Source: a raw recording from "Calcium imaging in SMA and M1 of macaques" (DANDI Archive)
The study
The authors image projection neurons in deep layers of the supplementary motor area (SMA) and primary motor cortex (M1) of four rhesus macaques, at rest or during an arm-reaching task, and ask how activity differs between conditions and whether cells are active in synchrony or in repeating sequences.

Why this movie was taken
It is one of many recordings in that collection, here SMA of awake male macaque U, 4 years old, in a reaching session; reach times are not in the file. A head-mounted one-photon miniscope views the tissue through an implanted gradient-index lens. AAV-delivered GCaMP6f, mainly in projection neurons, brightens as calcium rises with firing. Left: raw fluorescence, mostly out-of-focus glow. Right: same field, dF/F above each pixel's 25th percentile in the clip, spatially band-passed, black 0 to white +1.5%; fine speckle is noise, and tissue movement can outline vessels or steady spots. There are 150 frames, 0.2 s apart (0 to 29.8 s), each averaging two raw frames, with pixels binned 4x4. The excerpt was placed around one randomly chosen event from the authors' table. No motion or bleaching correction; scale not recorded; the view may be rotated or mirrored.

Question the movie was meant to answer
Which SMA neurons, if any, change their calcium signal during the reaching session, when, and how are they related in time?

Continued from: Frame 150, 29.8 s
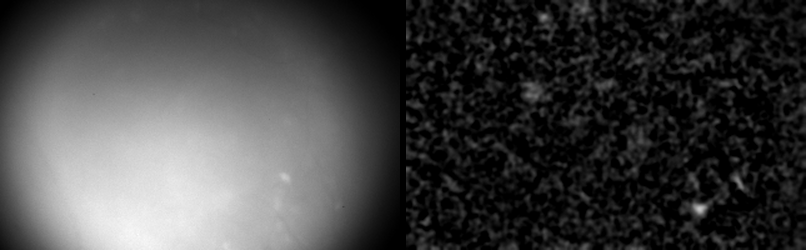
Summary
Projection neurons in deep SMA send its output to targets that, from other work, include M1 [PMC6890803] and the spinal cord [PMC7548435]. When they fire, calcium enters and GCaMP6f brightens; as firing slows, clearance wins and the signal fades. Here about ten neurons probably did this, mostly at different times, and several did it more than once. A lower cell was already active at 0 s and faded over about four seconds. A neighbour followed from 4.0 s, with a third cell from about 5.0 s. A cell farther up was active from about 4.2 s, peaked near 6.0 s, and fired again at about 9.2 and 10.8 s. The mid-field cell fired at 8.2 s and the cell below it at 11.2 s. An upper-edge neuron rose from 13.4 s, and the cell below it held high calcium from 16.2 to 18.2 s, then faded slowly. The mid-field cell fired again, more strongly, from 23.2 s, and the cell below it gave a small burst at 23.8 s. A small source near the lower edge flashed at 1.4, 13.0, 18.2 and 22.4 s. A cell beside the first pair fired at 26.6 s and rose again at 29.8 s. Streaks moving along a curved path probably mark blood flow.

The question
The movie answers this partly. The firmest cases are the lower cell (0 s, onset unseen), the second neuron (4.0 s), the cell farther up (6.0 s), the mid-field cell (8.2 and 23.2 s), the cell below it (11.2 s), the upper-edge neuron (13.4 s) and the cell below that (16.2 s). Peaks were mostly staggered, with overlapping tails. The third cell began about a second after the second and outlasted it, so it is probably not that cell's neurite. The mid-field cell led the cell below it twice, but by about 3 s and then about 0.6 s, so the same order returned without fixed timing. Two cases cannot show a repeating sequence. Synchrony cannot be excluded for weak signals, such as the upper-edge spots at 29.4 s, one of which is the 13.4 s neuron's site. Without reach times, no activity can be linked to movement.

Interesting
1. Decays were slow. The clearest transients took about 1.2 to 3.2 s to halve, whereas GCaMP6f in hippocampal dendrites needs roughly 0.3 s after five spikes (inferred from PMC5138832). This could mean sustained firing, as in preparation or holding, or slow clearance from heavy calcium loading or buffering by the indicator. In a resting clip from the same animal most transients also took over a second to halve, so slow decay is not special to reaching. I am moderately confident of prolonged spiking in the cell with a two-second plateau, less so elsewhere. Simultaneous electrophysiology, or aligning transients to reach events, would test it.

2. Streaks passed the same way along one vessel in clusters: often between 0 and 1.4 s, 5.6 and 13.2 s, 18.8 and 19.8 s, and after 26.6 s, with few clear passages between. They may be plasma gaps between red cells, so flow may be uneven. I am fairly sure they are vascular, but unsure whether flow relates to firing. A labelled plasma dye and faster imaging would test both.

3. The upper neighbour of the first pair was bright at rest yet only weakly raised, at 0 to 2.2 s and after 28.0 s, while several active cells had no distinct resting body. It may be overfilled with indicator, unhealthy or simply little recruited; focus could also explain the dim ones. My confidence is low. Repeat sessions, a focus series and histology for nuclear GCaMP would help.

